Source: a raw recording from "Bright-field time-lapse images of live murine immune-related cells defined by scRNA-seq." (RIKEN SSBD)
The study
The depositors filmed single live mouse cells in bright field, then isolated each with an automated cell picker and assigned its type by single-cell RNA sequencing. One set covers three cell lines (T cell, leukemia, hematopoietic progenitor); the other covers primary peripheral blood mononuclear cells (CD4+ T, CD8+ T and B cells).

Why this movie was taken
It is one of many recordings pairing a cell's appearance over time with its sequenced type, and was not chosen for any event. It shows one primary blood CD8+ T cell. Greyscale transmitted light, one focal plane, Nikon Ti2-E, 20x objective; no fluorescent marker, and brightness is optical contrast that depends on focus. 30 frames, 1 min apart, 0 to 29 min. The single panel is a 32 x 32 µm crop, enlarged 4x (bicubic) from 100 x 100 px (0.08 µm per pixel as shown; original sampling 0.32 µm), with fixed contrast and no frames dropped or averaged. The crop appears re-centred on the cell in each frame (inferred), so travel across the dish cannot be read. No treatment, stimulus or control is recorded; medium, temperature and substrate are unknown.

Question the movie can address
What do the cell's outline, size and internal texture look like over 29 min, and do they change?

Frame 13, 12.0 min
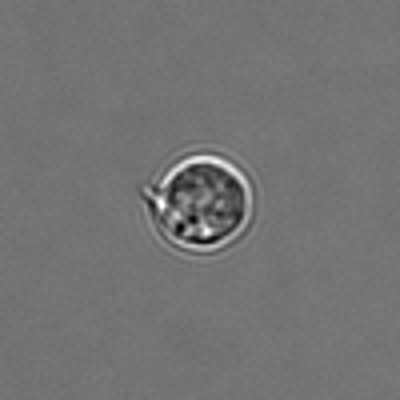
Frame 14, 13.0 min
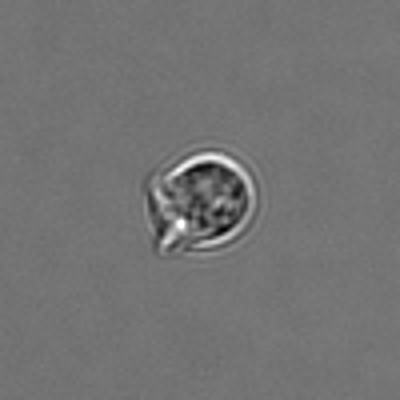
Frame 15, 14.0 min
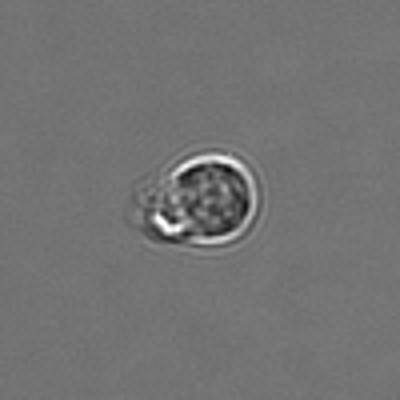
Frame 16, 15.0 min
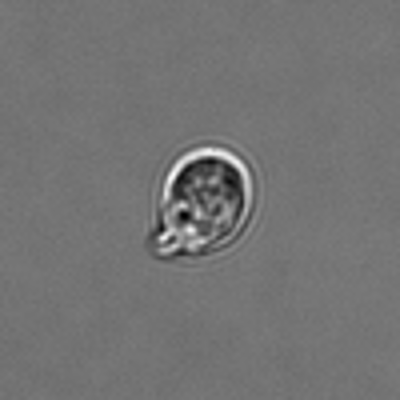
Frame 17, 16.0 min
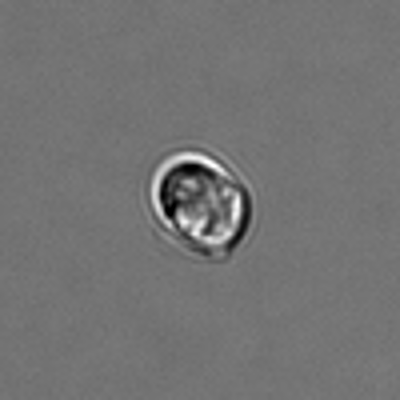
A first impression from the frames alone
The active protrusion site travels about half-way round the cell, mostly in one rotational sense. Seen: the spike at 12 min, broad margin and lobe at 13–14 min, knob at 15 min, pale corner bump at 16 min, smooth cap at 17 min, ridge and spike at 18 min and rim break at 19 min lie at successive positions around the margin, counterclockwise as displayed. They sweep roughly 180° in 6–7 min by eye, with small backward steps around 14 and 17 min. The notes treated this as an unstable axis, and the summary compared only 14 with 18 min. Inference: instead of random re-siting, a protrusive zone may circulate around the cortex, or the whole cell may turn slowly while carrying one structure that changes form. Circulating blebs (circus movements) are known in some embryonic cells; nothing here establishes them in this cell. In contrast, the first burst (2–4 min) kept nearly the same bearing. This is one sweep sampled once a minute, so chance ordering is possible.

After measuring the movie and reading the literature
T cell's protrusion site moves by short hops
In one burst a round mouse killer T cell put out protrusions close to where the last had been and the site ended half-way round the cell, but over the whole film hops went one way six times and the other way seven, so rotation is not shown.

This mouse blood CD8+ T cell is mostly round and protrudes in bursts. The first reader saw the site of protrusion travel half-way round the margin in the second burst, mostly one way. The test against a fixed rotational sense comes first: over the whole movie 6 adjacent-frame steps go counterclockwise and 7 clockwise.

The path itself is there. Outlines reach 1.30-1.71 body radii in frames 13-19. Bearings scored on shuffled, rotated and mirrored frames run 174, 208, 202, 228, 314, 288, 353 and 351 degrees over frames 13-20, net +177, with 4 of 7 steps forward. I had seen the film, so blinding is partial. The burst also includes frame 12, at 306, and a rim mark in frame 21, at 302; over 12-21 the net turn is -4.

What survives is short hops. Adjacent bearings are closer than in shuffled order across the whole movie (mean 51 degrees, p=0.008), although outside the chosen window four steps are too few to say (p=0.45). A second cell, CD4+, scored likewise, gives mean hops of 25 degrees between clear marks (p=0.002). That is 2 of 2 cells scored.

The evidence for rotation is mixed. In the reader's favour, a steady drift fits frames 13-20 better than two fixed sites in every scoring, and net turn with small steps is jointly rare (p about 0.001). Yet among shuffles with steps as small, 40-100% turn as far, and unbiased steps match the net in 14-32% of runs. The CD4+ cell has a clockwise run, 181 to 48 degrees in four minutes, with all 6 clear steps clockwise (p=0.031) but 10 of 13 with faint marks (p=0.12). Circulation therefore stays open.

Whole-cell turning is untested in effect: texture largely decorrelates in a minute, while the control cell retains 0.92 and a synthetic turn is recovered. Cause and mechanism are untested.

The data are unaveraged crops in one focal plane. Re-centring cannot rotate them (inference), but projection hides sites facing up or down, and one-minute sampling could turn fast motion into an apparent slow drift. Dictyostelium waves at ~36 um/min would circle a 4.2 um-radius cell in under a minute. That study, the nearest I read, already has transient patches anywhere on round cells and short-lived correlation of protrusion site. The record reports nothing on this. What is left is a T-cell case, with slow circulation at about one in six.

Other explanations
1) Protrusive zone circulating in one sense for several minutes, sense differing between cells. About 20%. For: net half-turn and linear fit; clockwise run in other6. Against: 3 of 7 steps backward in the window, 6 v 7 in the movie, frame 12 does not fit; in other6 significance goes when faint marks are included.
2) Cell turning or tumbling carrying one structure. About 15%. The test could not decide. Texture peak between consecutive frames 0.43 v 0.38 at 12-min lag, against 0.92 in quiet cell other4; a synthetic 40-degree turn is recovered. For some retained pattern: 11 of 29 consecutive pairs exceed the 95th percentile of the 12-min lag. Against in-plane turning: in pairs 14-15, 15-16 and 16-17, which exceed it, best texture angles are +51, +93, +174 while the site moved -6, +25, +86.
3) Strictly two fixed sites in succession. About 4%: worse fit in every scoring.
4) Optical or cropping artefact. About 1%: outlines extend to 1.7 radii; re-centring moves but does not rotate the crop (inference).

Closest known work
Nearest: PMC3305346 (passages read), Dictyostelium shape waves. Same: round non-adherent myosin-II-null cells with localised transient protrusive patches that can appear anywhere; protrusion location travels along the boundary and is correlated on short times (~20 s). Differs: amoeba, seconds sampling, waves ~36 um/min in non-adherent polarised cells. Left as new: only a case in blood T cells with site correlation over about a minute or more.
PMC3212573 (passages read): pseudopod bumps move rearward in ~1 min on suspended cells; no circulation round a round cell in what I read.
PMC10553818 (passages read): neutrophil-like HL-60 fronts destabilised by local Rac inhibition; cells can be made to turn continuously. Polarised, optogenetically driven cells.
PMC7028084 (passages read): primary CD8+ T cells, lamellipodia, blebbing after Arp3 reduction; no bearing sequence in what I read.
PMC9337749 (opened): no match for circus, circumference or rotation.
Abstracts only: PMC7725310, start of a first pseudopod is random; PMC5762918, fast cortical waves in stimulated immune cells.
Circus movements in embryonic cells: established knowledge; searches returned no primary paper.

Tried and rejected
Rim-deviation bearing: mis-sites visible protrusions because the upper rim dominates. Automatic bearings across movies: unreliable in bipolar cells and with a second body in view; too few frames in other6, replaced by partly blind scoring. Texture correlation: valid on controls, undecided here. My first draft said that no other movie showed a one-way run; the other6 scoring corrected that, and I raised the circulation probability.

